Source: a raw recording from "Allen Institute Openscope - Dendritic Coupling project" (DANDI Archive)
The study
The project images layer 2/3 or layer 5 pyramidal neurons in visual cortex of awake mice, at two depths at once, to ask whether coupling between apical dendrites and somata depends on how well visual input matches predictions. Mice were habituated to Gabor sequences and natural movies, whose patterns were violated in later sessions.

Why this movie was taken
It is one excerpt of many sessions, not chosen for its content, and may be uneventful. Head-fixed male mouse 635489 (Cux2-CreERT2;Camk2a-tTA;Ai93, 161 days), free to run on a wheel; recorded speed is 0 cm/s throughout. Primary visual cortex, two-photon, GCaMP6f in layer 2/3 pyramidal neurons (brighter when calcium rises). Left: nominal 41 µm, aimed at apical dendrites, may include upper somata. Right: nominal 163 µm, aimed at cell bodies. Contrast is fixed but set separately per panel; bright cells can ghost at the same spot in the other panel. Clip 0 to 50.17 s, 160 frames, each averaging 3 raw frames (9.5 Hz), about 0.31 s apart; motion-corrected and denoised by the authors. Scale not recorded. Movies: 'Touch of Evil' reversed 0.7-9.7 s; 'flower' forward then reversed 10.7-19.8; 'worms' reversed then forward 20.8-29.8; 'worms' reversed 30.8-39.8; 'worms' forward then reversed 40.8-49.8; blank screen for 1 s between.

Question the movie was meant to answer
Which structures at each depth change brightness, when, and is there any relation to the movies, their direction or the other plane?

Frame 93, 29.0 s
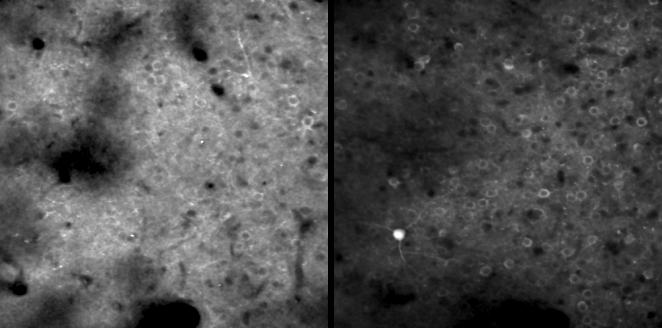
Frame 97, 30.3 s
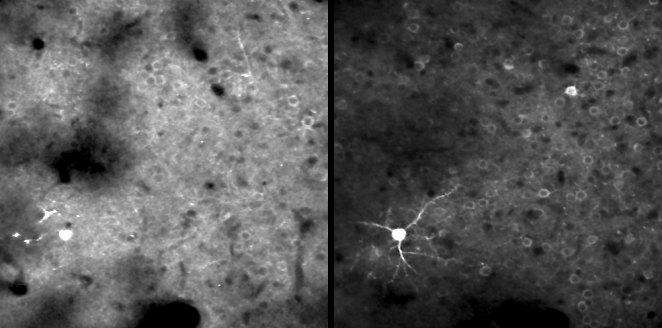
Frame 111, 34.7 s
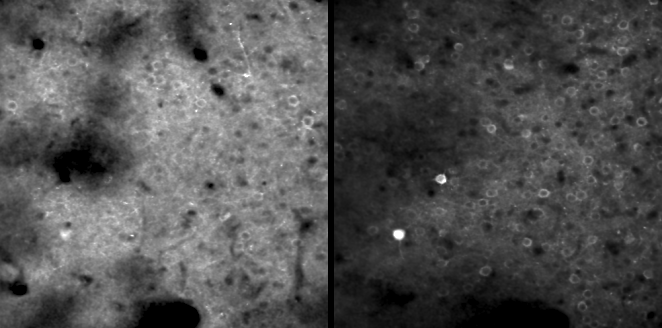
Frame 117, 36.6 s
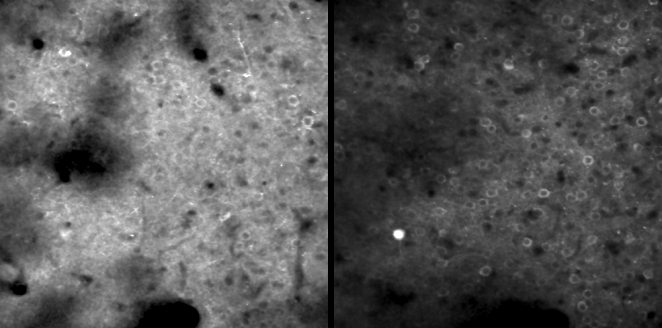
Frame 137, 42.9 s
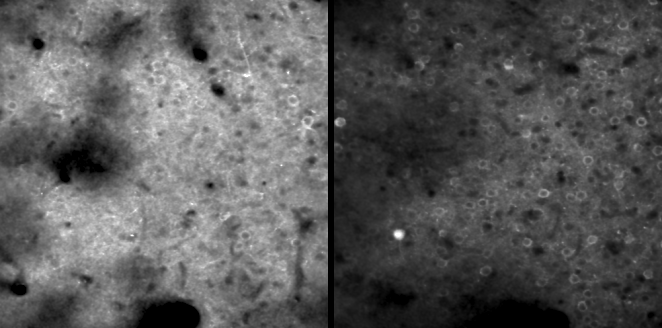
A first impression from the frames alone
One neuron steps up in calcium, holds a plateau for about 3 s, floods its whole visible tree, then takes more than 10 s to recover. Seen: the dendrites become clear at 26.2-26.8 s and stay visible to 29.0 s. They fill abruptly by 29.7 s, when fine outer branches also shine. Thin branches dim first, and the soma reaches its pre-burst size and brightness only near 42 s. Other cells usually clear within about a second. Established: spike bursts load dendrites with calcium, and high indicator levels slow clearance. Inference: an unusually active, indicator-loaded cell, with a sustained depolarisation that escalated into a high-frequency burst. The mouse was still and the burst began before film offset, so neither running nor offset explains it.

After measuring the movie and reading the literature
Denoising probably fakes a glow before a burst
A very bright, indicator-filled neuron really does light up its whole visible tree for about a second and its cell body then fades over about ten seconds, but the three-second "plateau" before the burst is most likely the authors' denoising software spreading the burst about 30 raw frames backwards and forwards in time.

The test that would settle this, the same seconds before denoising, cannot be run, because only the denoised file is available. What follows rests on timing and controls.

A permanently bright pyramidal neuron in the deep plane has one very large calcium event near 30 s. The first reader saw a dendritic plateau of about 3 s, a flood and a long recovery. All are in the pixels, but probably with different causes.

The flood is real. Dendrites go from +176 to +1966 units in three frames, peaking at 29.9 s, and the shallow tuft fills with them. Spikes were not recorded.

The plateau is most likely leakage by the denoiser (about 88%). It is 6.3% of peak, begins about 10 shown frames (30 raw) before the flood and is mirrored after it. Unrelated bright sites do the same: the commonest step lag is -10 in 5 of 5 denoised movies, from three mice, but not in the one non-denoised movie. A step over 2% of peak precedes 438 of 563 denoised sites against 37 of 91 non-denoised sites at matched times, and a pedestal injected into the latter is detected (66 of 91). In this neuron, a free fit gives a half-width of 33-34 raw frames. The soma ghost shows only a blip. The denoiser is not named in the record, so its design is inferred.

Several results count against a complete explanation. One of ten denoised panels lacks a consistent step (20 of 41 sites positive), and one non-denoised panel has a small one (1.8%, 25 of 31). This neuron's pedestal is above its panel's 75th percentile, and its early part exceeds the prediction. A small real dendritic rise is therefore not excluded.

The slow recovery belongs to the cell body. Dendrites fall by half in 0.6-0.9 s, like 48 other cells (median 0.63 s); rings at the soma take 1.6-2.2 s, and 5-6 s to reach 10% at 4-8 px, with brief clipping near the peak. Averaging three raw frames cannot create 10 s, and the denoiser shelf ends about 3 s after the burst; clipping exaggerates only the centre. Nuclear indicator is plausible but untested. What appears to be the same cell floods twice two days earlier with a slowly fading soma.

Of papers opened, PMC12552699 warns of denoised signals depending on future frames, and PMC9699699 describes slow signals in nucleus-filled neurons. What is left as new is only the measured pedestal in these files.

So 'sustained depolarisation escalating to a burst' is not supported, 'very active, filled cell with slow recovery' is. Faint signals within about 3 s of a bright event in these five denoised clips should not be read without the raw data.

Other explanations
- Genuine dendritic depolarisation before the burst, wholly or as a small part under the pedestal (about 7-12%). For: this cell's pedestal (6.3%) lies between the 75th and 95th percentiles of other sites in its panel (5.0%, 8.7%; median 3.2%); its early part exceeds the flat-window prediction (123 v 70 at frame 86); it varies 3.5-9.8% by branch. Against: its timing matches the step at unrelated sites, a mirror shoulder follows, and the soma ghost does not stay up.
- General biological plateau before bursts in all cells (<2%): would need one onset of about 30 raw frames and a matching offset in three mice; but the non-denoised right panel also has a small positive step (1.8±0.6%, 25/31 sites), so minor slow biology is possible.
- Slow recovery from display saturation alone (about 10%): rings that clip only briefly still show slow t10 (5.3-6.3 s).
- Slow recovery from continued somatic firing (about 20%): cannot be excluded without spikes; against, dendrites return to baseline first.
- Epileptiform event (<3%): seen in 1 of 7 Cux2;Camk2a-tTA;Ai93 mice (PMC5604087); no field-wide flash here (sampled picture means 80-94, burst 84.6-87.3).
- Film offset or running: rise precedes offset, speed 0; one event, no test possible.

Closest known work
- Nearest opened: PMC12552699 (passages; FAST): self-supervised denoising relying solely on temporal redundancy causes a 'phantasm of temporal causality', restoration depending on future signals. Same: proposed mechanism. Left as new: only the measured ±30-raw-frame pedestal in these files, a technical detail.
- PMC10766531 (passages; SRDTrans): dissimilar adjacent frames distort kinetics; DeepInterpolation and DeepCAD are inaccurate at low imaging speed or fast activity. Differs: no ±30-frame shelf in the passages read.
- PMC8833814 (DeepInterpolation): not openable; its window is from memory, a lead only.
- PMC9699699 (passages; GCaMP-X): nucleus-filled GCaMP6m neurons show wider transients and slower on/off rates. Same: slow recovery in a filled cell. Differs: viral GCaMP6m in S1 v one transgenic GCaMP6f V1 cell.
- PMC5604087 (passages): epileptiform events in 1/7 mice of this genotype; network events.
- PMC6974354 (abstract only): tuft-wide calcium coupled to soma in V1 layer 5; differs in layer.

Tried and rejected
Measurements against my reading:
- other4 R has no consistent pre-event step at the fixed test lags (20/41 positive), although -10 is the commonest lag when both its panels are pooled (34/77).
- Non-denoised right panel has a small positive step, 1.8±0.6% pre (25/31 sites) and 2.1±1.0% post; the left panel has none (0.6±0.7%, 30/60).
- 67 of 563 denoised sites have no positive step.
- The flat window underpredicts the early plateau and frames 101-102.
Limits: the non-denoised control is one clip from another mouse, at 38.1 Hz and lightly smoothed; a check compared it at 2.1 s, corrected to 3.15 s in a check.
Methods dropped: broad dendrite masks (neuropil swamped the plateau); saturated right soma; ghost-centre exponential fits (unstable); left branch left out of the mean for a neighbour's event. The step histograms pile up at the search edge (-6), ignored.

